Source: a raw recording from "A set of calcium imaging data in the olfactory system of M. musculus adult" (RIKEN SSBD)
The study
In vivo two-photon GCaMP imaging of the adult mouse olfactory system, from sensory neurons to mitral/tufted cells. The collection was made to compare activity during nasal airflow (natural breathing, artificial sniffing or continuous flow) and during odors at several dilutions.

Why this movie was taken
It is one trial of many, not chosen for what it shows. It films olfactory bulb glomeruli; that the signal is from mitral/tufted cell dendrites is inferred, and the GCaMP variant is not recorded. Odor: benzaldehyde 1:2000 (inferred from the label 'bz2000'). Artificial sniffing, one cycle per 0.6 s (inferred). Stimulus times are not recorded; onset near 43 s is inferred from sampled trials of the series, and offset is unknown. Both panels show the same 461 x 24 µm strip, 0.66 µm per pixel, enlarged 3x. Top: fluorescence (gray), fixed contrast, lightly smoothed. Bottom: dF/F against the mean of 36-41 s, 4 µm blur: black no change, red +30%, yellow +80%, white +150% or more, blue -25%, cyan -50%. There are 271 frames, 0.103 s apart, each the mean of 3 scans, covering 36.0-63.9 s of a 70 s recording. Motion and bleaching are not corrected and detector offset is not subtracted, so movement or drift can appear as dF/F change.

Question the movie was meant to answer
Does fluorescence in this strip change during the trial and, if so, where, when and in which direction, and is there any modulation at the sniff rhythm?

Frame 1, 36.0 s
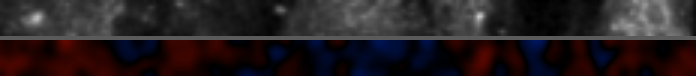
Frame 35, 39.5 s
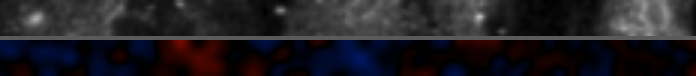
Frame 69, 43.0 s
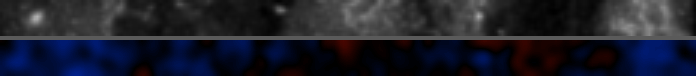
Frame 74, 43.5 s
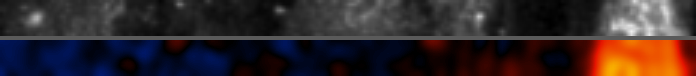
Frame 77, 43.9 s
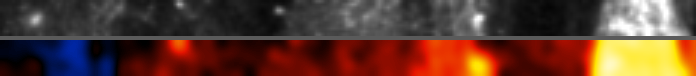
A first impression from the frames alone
The brightest glomerulus changes its place in the sniff cycle three times while the far end glomerulus keeps its own. Seen: before odor both end glomeruli peak within about 0.05 s of each other. During odor the brightest one peaks about 0.15 s earlier in the cycle. After the odor bursts fail, it peaks near 56.8, 57.4 and 58.0 s, almost opposite to the far end peaks near 57.1, 57.7 and 58.3 s, which keep their pre-odor timing. Known: odor concentration and receptor affinity can shift input latency. Inference: the early shift fits strong odor input, and the late shift fits weak residual odor or inhibition arriving with the airflow burst. One possibility is that airflow and residual odor act as two inputs with different latencies, and that odor exposure has removed the airflow one. A persistent change of phase after odor would matter for any sniff-timing code.

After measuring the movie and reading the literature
One smell unit flips its rhythm after odor
In one recording, one smell-processing unit of a mouse's olfactory bulb peaked earlier in all 19 sniff cycles measured during an odor, then at nearly the opposite moment of the sniff in all 9 cycles measured over the next five seconds, while a unit at the far end of the image kept its timing before and after the odor.

This is one glomerulus in one odor trial. No second odor trial, sniff-pressure trace or odor trace exists here, and axial motion could not be measured directly, so the cause is untested.

With artificial sniffing alone, the brightest glomerulus (R) and the far-end one (L) rise and fall every 0.60 s and peak within 0.03 s of each other. Fluorescence between glomeruli keeps the same rhythm throughout and served as the clock. Before odor R lies within 0.1 s of it in 11 of 11 cycles.

During odor R brightens and peaks about 0.15 s earlier, in 19 of 19 cycles. L is suppressed and its rhythm falls to 2-3%, so its timing there is weakly defined. When odor drive collapses near 55.6 s, L recovers at about its old phase. R instead peaks when L is lowest: from 56.4 to 61.5 s it is more than 0.2 s from the clock in 9 of 9 cycles, the first six close to exact antiphase, the last three weak. It then loses the rhythm and sits below baseline.

Without odor, in the same strip, R stays within 0.1 s in 42 of 42 cycles. Saturation, lateral movement and choice of pixels do not explain the flip, and R's sharpness gives no sign of sniff-locked defocus, though that is only a proxy. The movie's frame averaging and slow indicator decay did not create a flip in simulation. Not every other region is fixed: J peaks later during odor and M's late rhythm is too weak to judge.

The early shift is expected. The probable source paper, unopened, concerns odor-dependent phase, and mitral-cell phase advance is described elsewhere. For the flip, I prefer residual odor swept away by each clean intake (40%), because the elevated signal fades as a residue would. Two results count against it: residual odor at its earlier latency gave at most -0.17 s in simulation, and R's cycle mean dips and regrows. Airflow-locked inhibition of a still-excited glomerulus is the main rival (30%); that the late rhythm resembles an inverted airflow rhythm describes it and does not prove inhibition.

The first reader's observation holds. Its early-odor reading fits; loss of the airflow response fits only after 61.5 s; a lasting phase change does not. The nearest opened paper reports mouse OFF responses opposite to ON responses, matching the rebound of L and undershoot of R. What may remain new is the within-sniff reversal. Repeats with nasal pressure and odor sensing, plus axon imaging, would decide: under washout the sensory axons should flip too.

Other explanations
1. Airflow-locked inhibition of a still-excited R (about 30%). For: the late phase is nearly the inverse of the airflow phase; R falls as L rises, and L rebounds as odor ends. The weights (-1.24 airflow, -0.01 odor; then -0.81, +0.08) restate that phase and are not independent evidence. Against: L still oscillates after 61.5 s with no antiphase rhythm in R, though R is dim then; R and L were in phase before odor.
2. Mitral and tufted dendrites with opposite phases dominating in turn (about 10%). For: opposite phases are known (PMC10957668, PMC7378796). Against: late pattern within R resembles pre-odor and odor patterns (r 0.88); fine intermingling not excluded.
3. Valve or flow change at offset (about 10%). For: dip and regrowth. Against: L and the clock keep phase in 9 of 9 late cycles.
4. Motion, focus or processing artefact (about 10%). Against: raw peaks show the flip; same phase in unsaturated pixels and across R; lateral sniff-locked shift at most 0.12 px. R's sharpness is less sniff-modulated late (1.7±0.6%) than pre-odor (4.6±0.7%), giving no sign of sniff-locked defocus. For: this is only a proxy; there is slow drift of about 1 px and an unexplained lasting dark patch near x 480.
5. Positive sum of fixed-latency airflow and odor inputs: rejected.

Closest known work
Nearest opened: PMC13066794 (passages): mouse glomerular OFF responses anticorrelated with ON responses, with suppression and rebound after offset. Same: L's rebound, R's final undershoot. Left as possibly new: the within-sniff near-antiphase rhythm.
PMC7378796 (passages): mitral cells phase-advance in excitatory odor responses; covers the direction of the first shift.
PMC10957668 (passage): mitral and tufted cells fire at different respiratory phases.
PMC3578271 (passages): OFF responses in 3% of juxtaglomerular cells and 2% of glomerular regions; no phase flip in those passages.
PMC4208450 (passages): retronasal drive on exhalation, which it says does not apply to orthonasal-only artificial sniffing.
PMC4672005 (passages): sharp responses delayed at lower concentration is the sign convention described; no antiphase.
PMC8059884 (passages): varied inhalation-linked latencies and slow returns after offset; no reversal.
Iwata et al. 2017: not opened; probably the closest.

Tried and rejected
Display saturation; lateral sniff-locked motion; change of sniff clock; a different subregion of R; detrending, since raw peaks show it; generic airflow change (0 of 42 control cycles shifted beyond 0.1 s); frame averaging, slow indicator decay or fixed-latency mixing. Sharpness proxy for focus showed nothing that tracks the flip, but is not a direct test. Dropped from my first draft: that neighbouring regions in general keep their timing (J shifts during odor). One script stopped before its folded waveforms; its correlations were redone.

